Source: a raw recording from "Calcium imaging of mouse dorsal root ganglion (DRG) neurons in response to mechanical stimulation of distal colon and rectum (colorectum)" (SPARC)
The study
The authors image mouse dorsal root ganglia (DRG) ex vivo, still connected to the colorectum, to find how colorectal sensory neurons respond to mechanical and chemical stimuli and where they lie in thoracolumbar and lumbosacral ganglia.

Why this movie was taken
It is one of many recordings collected across ganglia and mice, not chosen for what it shows, and may be uneventful. It films the T13 DRG of a male mouse (8.8 weeks, saline group). VGLUT2 sensory neurons express GCaMP6f (brighter when calcium rises); only a small share of a ganglion's neurons serve the colon. The stimulus, inferred from the file name, is probably graded colorectal distension (15 to 60 mmHg); onset times are not recorded. Top: widefield fluorescence, reduced in size. Bottom: the same field, aligned, showing each spot's rise over its baseline relative to its surroundings (black none, white 4%), lightly smoothed in space and time. The bottom panel hides field-wide changes; focus shifts, movement or debris can light it up, and rings or crescents are probably dust. 175 frames, one in 20 kept, about 0.2 s apart, about 35 s (timed from this mouse's other recordings); brief events may be missed. Scale unknown.

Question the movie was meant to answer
Do any neurons in this ganglion change calcium during the recording, and if so, where and when?

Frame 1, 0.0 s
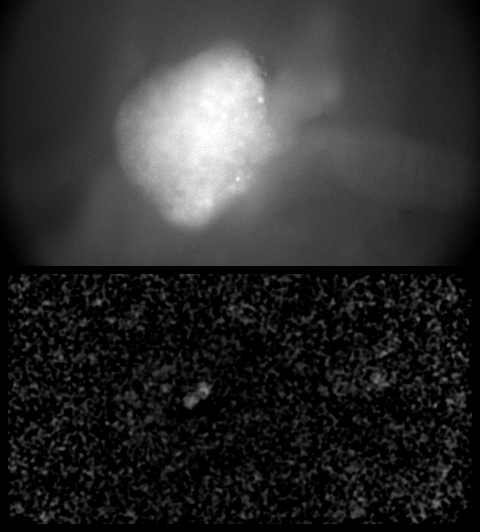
This T13 dorsal root ganglion is a compact cluster of sensory cell bodies, each with one axon that splits into a branch to the periphery and a branch to the spinal cord. The paler bands leaving it are probably its nerve and roots. When the colon wall is stretched, mechanically gated channels in the endings of colonic afferents depolarise them and spikes travel toward the cord. Spikes that invade the soma open voltage-gated calcium channels, and GCaMP6f brightens, typically within a fraction of a second, then fades over a second or so as calcium is cleared. The experiment asks which of these VGLUT2 neurons respond, probably to graded distension; only a few should serve the colon.

Most of the ganglion looks quiet. Its strong, diffuse glow is resting GCaMP6f from many stacked somata, plus tissue autofluorescence, so single cells are hard to resolve. A few bright points along one margin could be calcium-loaded or damaged cells, or autofluorescent material. The exception is a two-lobed patch near the ganglion's centre, already modestly above baseline. It may be two neighbouring neurons, or one irregular source, with ongoing activity or raised calcium, but one frame cannot exclude movement or drift. Fainter patches outside the ganglion are not convincing cells.

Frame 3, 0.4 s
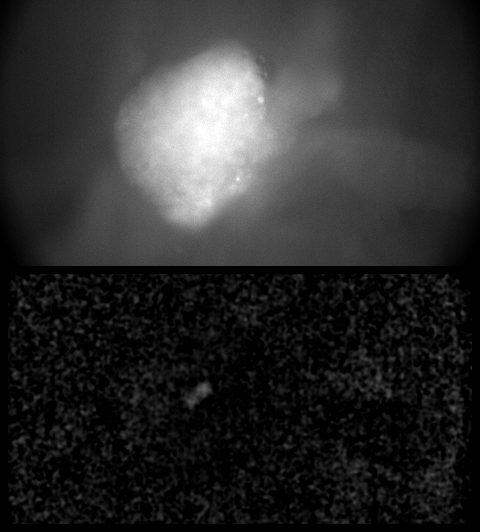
No neuron starts a new calcium response in these 0.4 s; the ganglion stays close to rest. The central two-lobed patch is the only source that holds its place and outline while everything around it flickers, so it is unlikely to be random noise. It looks slightly dimmer, but the background grain has faded too, so I would not yet call this calcium being cleared. If it is a soma or a touching pair, calcium is staying modestly raised, perhaps through steady low-rate firing or the tail of a response that began before the recording. A small fixed offset from drift or slow bleaching would look much the same, and only a clear rise or decay would separate these.

The faint patches beyond the ganglion, over the nerve or root tissue, change shape from moment to moment and sink toward the noise, which strengthens the view that they are not cells. Nothing here yet points to a response to distension.

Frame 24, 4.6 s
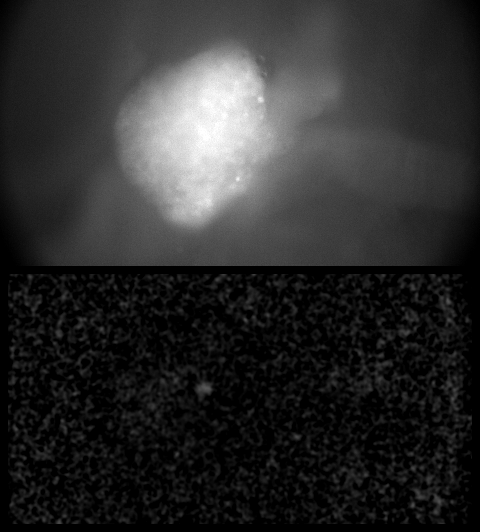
The central patch now behaves like two sources, probably two touching neurons rather than one irregular cell. The lobe farther from the nerve exit fades first, halving by about 1 s and merging into the noise by about 2.4 s. Its neighbour dips by about a third near 2 s, climbs back almost to its opening level by 4.0 s and is easing again at 4.6 s. A shift of the whole ganglion should have affected both lobes together, and the ganglion moves by far less than a soma's width, so the split favours cell-specific calcium, although a small local focus change remains possible.

In the fading cell, firing has probably stopped or slowed, leaving pumps and exchangers to clear calcium over a second or two. Its rise must predate the recording, so its trigger is unknown. The other cell's climb needs fresh calcium entry, so it is probably still firing intermittently rather than only clearing calcium more slowly.

No other neuron switches on. The weak haze over the nerve or root tissue keeps roughly its place and fades slowly, more like drift than random flicker alone, but still not like cells.

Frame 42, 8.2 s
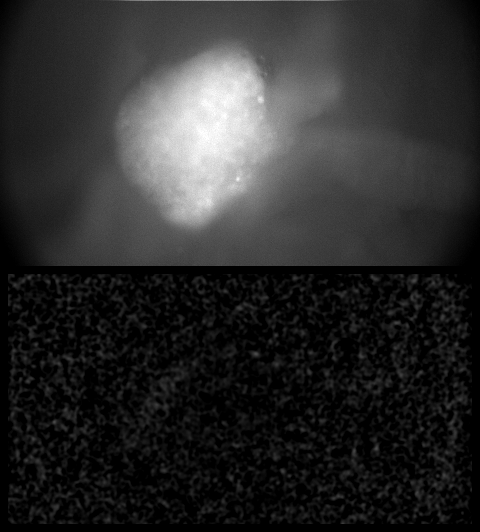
The second central neuron has now returned to rest, so the ganglion has no clearly active cell. Its signal is about half its 4.0 s peak by 5.2 s, weak but still present at 5.8 s and lost in the noise by about 6.8 s, with no rebound. A fall over roughly two seconds, just after a fresh climb, fits spikes thinning out and then stopping, after which pumps and exchangers cleared the calcium. It fits bleaching less well, though a small local focus change could look similar. Because both cells began raised and fell at different times, they probably stopped firing independently; whether either serves the colon is unknown.

A weak, broad haze persists within the ganglion on the side away from the nerve exit, becoming a vague oblique band by 8.2 s. It covers many somata without resolving any, so slow tissue movement or out-of-focus signal is likelier than recruitment. A faint speck near the bright marginal points at 8.2 s is too weak and brief to call a response.

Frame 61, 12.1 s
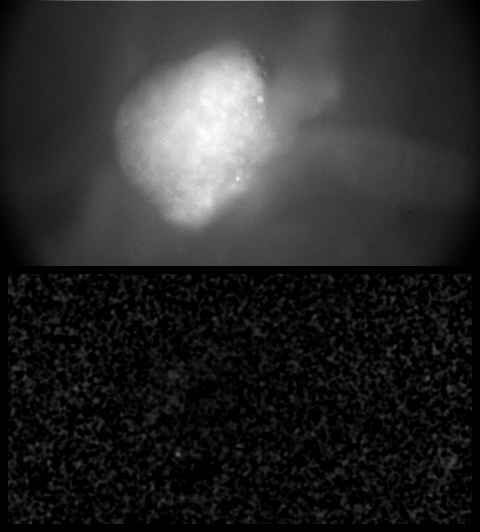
One of the opening pair probably fires again, weakly and briefly. The central cell nearer the nerve exit rises at about 9.8 s, reaches about half its opening level near 10.2 s and is gone by 11.1 s, as if a few spikes let in calcium that was cleared within a second. A small spot beside it is raised from about 10 to 11.7 s, perhaps another neuron, but is too weak to be sure.

Two faint points also appear in the far end of the ganglion. One rises from about 8.9 s, peaks near 10 s and fades over some two seconds. The other appears at 9.3 to 10.1 s, is lost at 10.9 s and returns in the same place from 11.3 to 12.1 s, so random noise is unlikely. Either could be a small neuron firing intermittently. The returning point is tighter than the central lobes and sits on a faint fixed speck, but the granules around it do not sharpen, so a focus change alone does not explain it well.

A point on the nerve-side margin flickers near 8.4 s and from 10.3 to 11.5 s over a bright granule, so it is not a secure cell. The broad haze still does not resolve into somata, which favours tissue movement over recruitment by distension.

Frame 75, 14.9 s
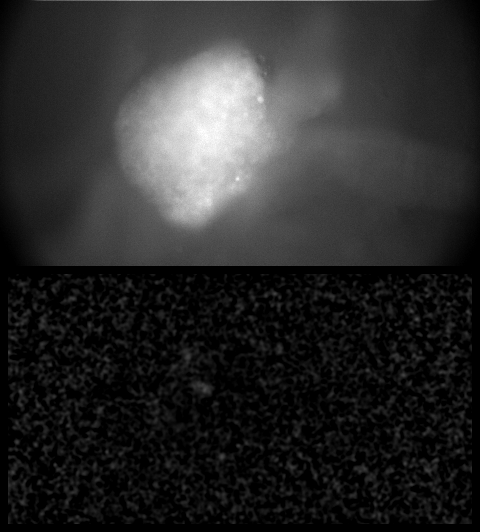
A central neuron probably fires a new burst here, the strongest since the opening pair faded. A compact, soma-like patch, absent at 12.5 s, appears by 12.9 s, is strongest around 13.5 to 14.5 s and is weaker but still raised at 14.9 s. That fits spikes opening calcium channels, then firing slowing as calcium is cleared. Its centre matches the longer-lasting lobe of the opening pair, so this is most likely the same cell firing again. The small amplitude may reflect dilution by glow from overlying somata.

A second source, closer to the ganglion's edge, appears by 13.7 s, is clear at 13.9 s and stays raised through 14.9 s, with only a small dip. It holds its place and is about as broad as the central soma, and its later onset favours a separate neuron over one tissue shift, though it is weaker and more diffuse.

The tighter far-end point fades after 12.5 s and is gone by 13.7 s, while the other far-end point is weakly raised again by 14.5 to 14.9 s; the identity of both is unresolved. Distension could have recruited the central cells, but spontaneous firing is equally possible without a stimulus time.

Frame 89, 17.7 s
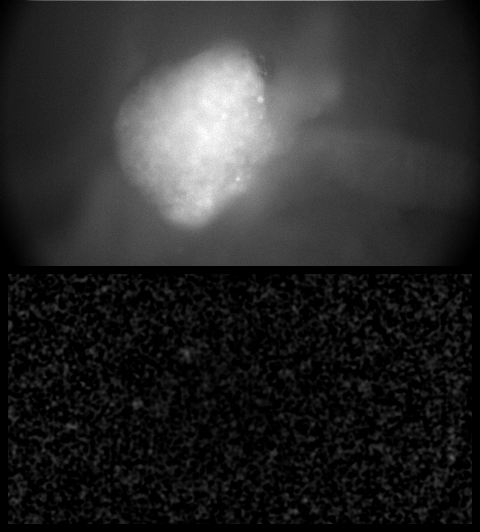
The central neuron gradually stops firing, while the source nearer the ganglion's edge holds its calcium raised. The central patch weakens by 15.3 s, lingers at about half its peak to 15.9 s and is lost by 16.5 s, fitting spikes that thin out before pumps clear the remaining calcium. Over the same period the edge source stays raised without a real break, strengthens slightly to a broad maximum near 17.3 s and is weaker at 17.7 s.

Its steady position and soma-like size make a neuron more likely. Calcium held up for about four seconds since it appeared suggests repeated firing, though the dips are too small to separate bursts. Opposite changes in the two sources argue against a shift of the whole ganglion, but not local movement. Prolonged firing could reflect held distension or spontaneous activity.

A faint, soma-sized spot near the margin opposite the nerve exit is rising at 17.3 to 17.7 s, perhaps a neuron starting to fire, but it is too new to call.

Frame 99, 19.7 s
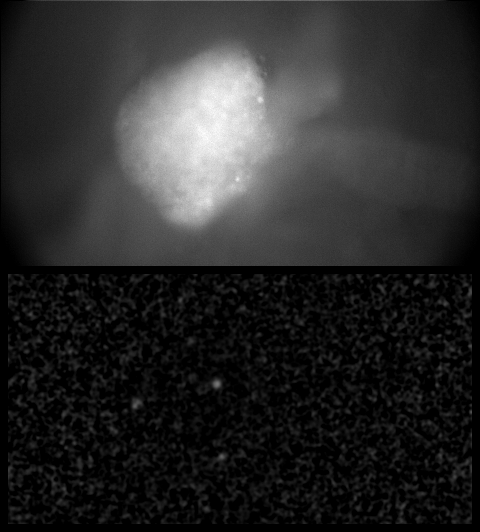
Several neurons become active within about two seconds, the strongest and most widespread activity so far. The spot near the margin opposite the nerve exit is probably a real neuron: it stays in place, brightens sharply by 18.7 s, holds through 19.3 s and weakens at 19.7 s, as if a stronger burst loaded the soma with calcium that is now being cleared.

A diffuse central patch rises by 18.1 s, peaks near 19.1 s and has mostly faded by 19.7 s. Its centre matches the cell that burst at 13 to 16 s, so that neuron is probably firing again. From 19.5 s a tighter, brighter source appears just beside it, more than a soma's width away, probably a neighbouring neuron starting to fire. One of the two earlier far-end sources also returns, hinted at by 18.5 s and steady from 18.9 s. Meanwhile, the edge source fades after 18.5 s and is lost by about 19.5 s.

These staggered, opposing changes favour separate neurons over whole-ganglion movement. Distension could recruit afferents with different thresholds this way, but chance overlap of spontaneous bursts remains possible without a stimulus time.

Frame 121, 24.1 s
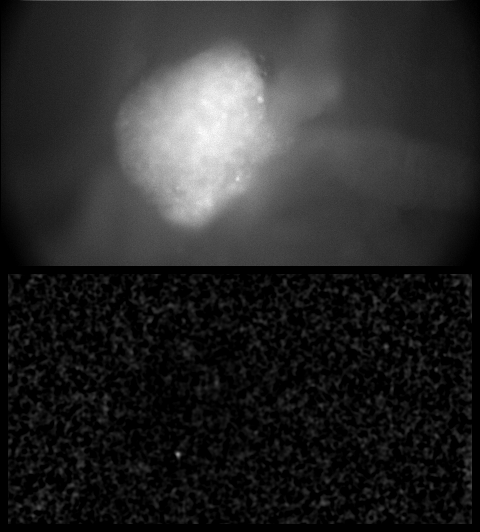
The activity peaks and then subsides, with the compact central neuron firing in separate bursts. It reaches nearly 3% above baseline by 20.1 to 20.5 s, drops to about half at 21.1 s, partly recovers at 21.7 s, falls close to rest by 22.9 s and rises a third time, more weakly, at 23.7 s. Each step fits a burst of spikes loading the soma, with time between bursts for partial clearance; the shrinking peaks suggest a fading drive or adaptation.

A second neuron, directly beside the earlier edge source, is absent at 19.9 s, rises from 20.1 s, peaks at 21.1 s just as strongly and is back near rest by about 23 s. Meanwhile the margin neuron fades by about 21.5 s and the far-end source holds until 22.3 s before declining. Those offset peaks strengthen the case for separate neurons. Most reach rest within about a second of each other, which could mean a shared drive such as distension was released, but unrelated spontaneous bursts remain possible.

By 24.1 s the edge source is weakly raised again. The tighter far-end point also brightens from 23.7 s on a fine fixed speck; the granules around it do not sharpen, so a small active neuron is at least as likely as a granule changing focus.

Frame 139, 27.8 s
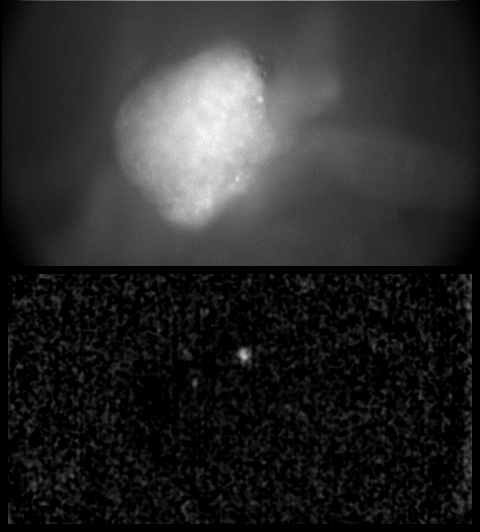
A neuron on the nerve-exit side of the ganglion, just inside the margin, starts firing and keeps its calcium raised, about as strong as the best central burst and much longer. This soma is barely hinted at by 25.3 s, distinct at 25.7 s, near its plateau by 26.1 s and slightly higher still at 27.8 s, about 2.5% above baseline. A rise within about a second followed by a plateau of nearly two suggests repeated spikes replacing calcium as fast as pumps remove it. It fits a slowly adapting afferent under held distension, but spontaneous tonic firing would look the same.

It is not quite alone. The edge source stays weakly raised throughout, and the compact central neuron gives one more small, brief burst near 27.2 s.

The tight far-end point brightens to 26.1 to 26.6 s, weakens by 27.2 s and is nearly gone at 27.8 s. Its fine raw speck brightens and dims with it while the granules around it keep their contrast, so passing through focus is not a good explanation alone; a small neuron, or part of one, is at least as likely. A small central spot at 27.8 s is too new to call.

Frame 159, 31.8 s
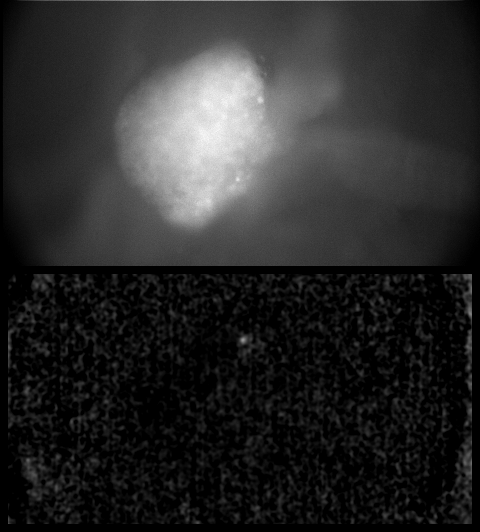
A second neuron, directly beside the nerve-side cell, fires a strong burst as that first cell falls quiet. The first soma holds its plateau to 29.0 s, is down to half by 30.0 s and is weak but still traceable at 31.0 s, so its spiking probably slowed or stopped near 29 s and calcium then cleared over two seconds. Its neighbour is barely visible at 28.4 s, already bright at 28.8 s, holds about 3% above baseline from 29.2 to 30.4 s, then halves by about 31.6 s and is still clearly raised at 31.8 s. That fast rise and slower fall fit spike-driven calcium entry followed by clearance.

Both sources are visible together from 28.8 to about 31 s, so this is not one cell shifting. The second looks tighter, perhaps a smaller or better-focused soma. The handover could reflect afferents with different thresholds or receptive fields, or chance. Coupling through satellite glia is less likely in so young an animal: in other work, dye-injected neurons in ganglia from 3-month-old mice showed no coupling to other cells (PMC9916822).

The edge source holds weakly to 30.4 s before fading, and one far-end source is faintly raised from 28.6 to 30.6 s. The small central spot sinks into the noise by about 29 s.

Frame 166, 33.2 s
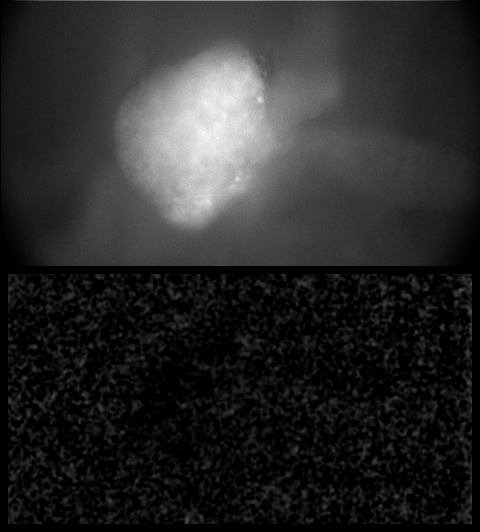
The second nerve-side neuron is finishing its response, and the ganglion approaches rest. The soma is still a distinct compact spot at 32.0 s, keeps weakening through 32.2 and 32.6 s, and leaves only a faint trace by 33.2 s, about a sixth of its peak. Its fall since 30.4 s has therefore taken nearly three seconds, which fits spikes thinning out or stopping while pumps and exchangers clear the remaining calcium. The nerve-side partner does not fire again; what little signal it had left keeps sinking.

A faint spot just inside the margin opposite the nerve exit appears at 32.0 to 32.4 s and sinks again by 32.6 s. It lies exactly where the margin neuron was active at 18 to 20 s and has the same size, so it is probably that cell responding again with a few spikes, at about half its earlier strength. So weak a rise could still be noise in part.

The near-quiet could follow release of distension or simply be a gap in spontaneous firing.

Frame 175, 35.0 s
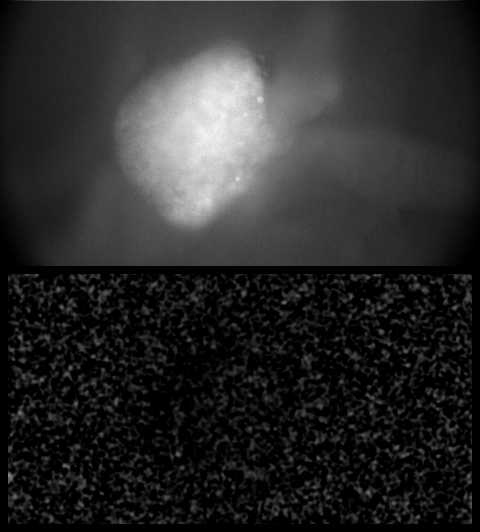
The ganglion ends the recording near rest, with no strong new response. The second nerve-side cell leaves only a trace at the noise level by 33.8 s and does not rebound, so its calcium has probably been cleared without a new burst. The margin neuron opposite the nerve exit gives a second weak rise around 33.4 to 34.0 s and is lost by 34.8 s, probably a few more spikes. By 35.0 s the fine flicker is stronger everywhere, including beyond the ganglion, so it is noise rather than recruitment.

The tight far-end point returns by 34.2 s and stays in place, weakly, to 35.0 s. The granules around it do not change, so a small neuron and a local focus change both remain possible.

Overall, a few neurons changed calcium. The most secure are a compact central cell in bursts from 19.7 to 23.7 s, a cell near the edge peaking at 21.1 s, and two nerve-side cells between about 25 and 33 s. Weaker sources, including a central cell that returned several times, came and went around them. This staggered, sparse activity is compatible with colonic afferents of different thresholds, but without stimulus times spontaneous firing fits equally well.

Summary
The T13 ganglion holds sensory cell bodies whose peripheral endings can turn colon stretch into spikes. Spikes that invade a soma open calcium channels, so GCaMP6f brightens; pumps and exchangers then restore rest. Most of this ganglion stayed quiet, and its changes were small, brief and staggered. A central pair began modestly raised (0.0 s); one lobe faded by about 2.4 s, the other climbed again to 4.0 s and was gone by 6.8 s. That second cell rose again weakly at 10 s, more strongly at 13 to 16 s, and at 18 to 19.5 s. A source nearer the edge stayed raised from 13.7 to 19 s and weakly from 24 to 30.5 s. A margin neuron opposite the nerve exit was active from 17.5 to 21 s and weakly at 32 to 34 s. Four neurons responded most strongly, each peaking near 3% above baseline: a compact central cell in bursts at 20.3, 21.7 and 23.7 s, a cell near the edge peaking at 21.1 s, and two neighbouring nerve-side cells, one raised from 25.7 to 30 s, the other from 28.8 to 31.6 s. The ganglion ended near rest. Two far-end points flickered repeatedly; small neurons or granules could explain them.

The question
Yes for a few neurons, and the movie shows where and when. The compact central cell (19.9 s), the edge-side cell (21.1 s) and the two nerve-side cells (27.8 and 29.2 s) rise and fall in place in the raw fluorescence, while the brightest granules keep their contrast and the ganglion moves by far less than a soma's width, so focus or movement is an unlikely cause. Other recordings of this ganglion agree: the second nerve-side cell fires strongly in the shear recording of the same field, and in the distension recording labelled layer 2 sources at the positions of the first nerve-side cell, the edge-side cell and the early-fading lobe of the opening pair become active. The returning central cell, the longer edge source and the margin neuron are probable but weaker. Whether distension drove any response, or whether these cells serve the colon, is not answered without stimulus times; spontaneous firing fits equally well.

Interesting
1. Two adjacent nerve-side neurons were active in succession, overlapping for about two seconds (28.8 to 31 s). Different thresholds or chance are the likelier reasons. Coupling through satellite glia is less likely in a saline-treated mouse of 8.8 weeks, since none of 148 dye-injected neurons was coupled in 3-month-old mice (PMC9916822), and in the shear recording the second cell fires without a clear response in the first. Confidence is high in two cells, low in any link. Repeated trials and full-rate onsets would test for consistent order; a gap-junction blocker such as carbenoxolone, despite its side effects, would probe coupling.

2. The first nerve-side soma held a plateau of about three seconds, while the compact central cell fired separate bursts. The cells may differ in adaptation, or in the drive reaching them. Confidence is high for the time courses, low for the cause. Controlled pressure steps with nerve or soma recordings would separate these.

3. The compact central cell's peaks shrank and spread out, at 20.3, 21.7, 23.7 and faintly 27.2 s, and its broader neighbour returned at least three times after the opening. Bursting could be spontaneous, follow colon contractions, or adapt to a held stimulus. Confidence is moderate that each is one cell, because the centres match, and low for the cause. Colonic retrograde tracing, pressure recording, and silencing colonic nerve input would test this.

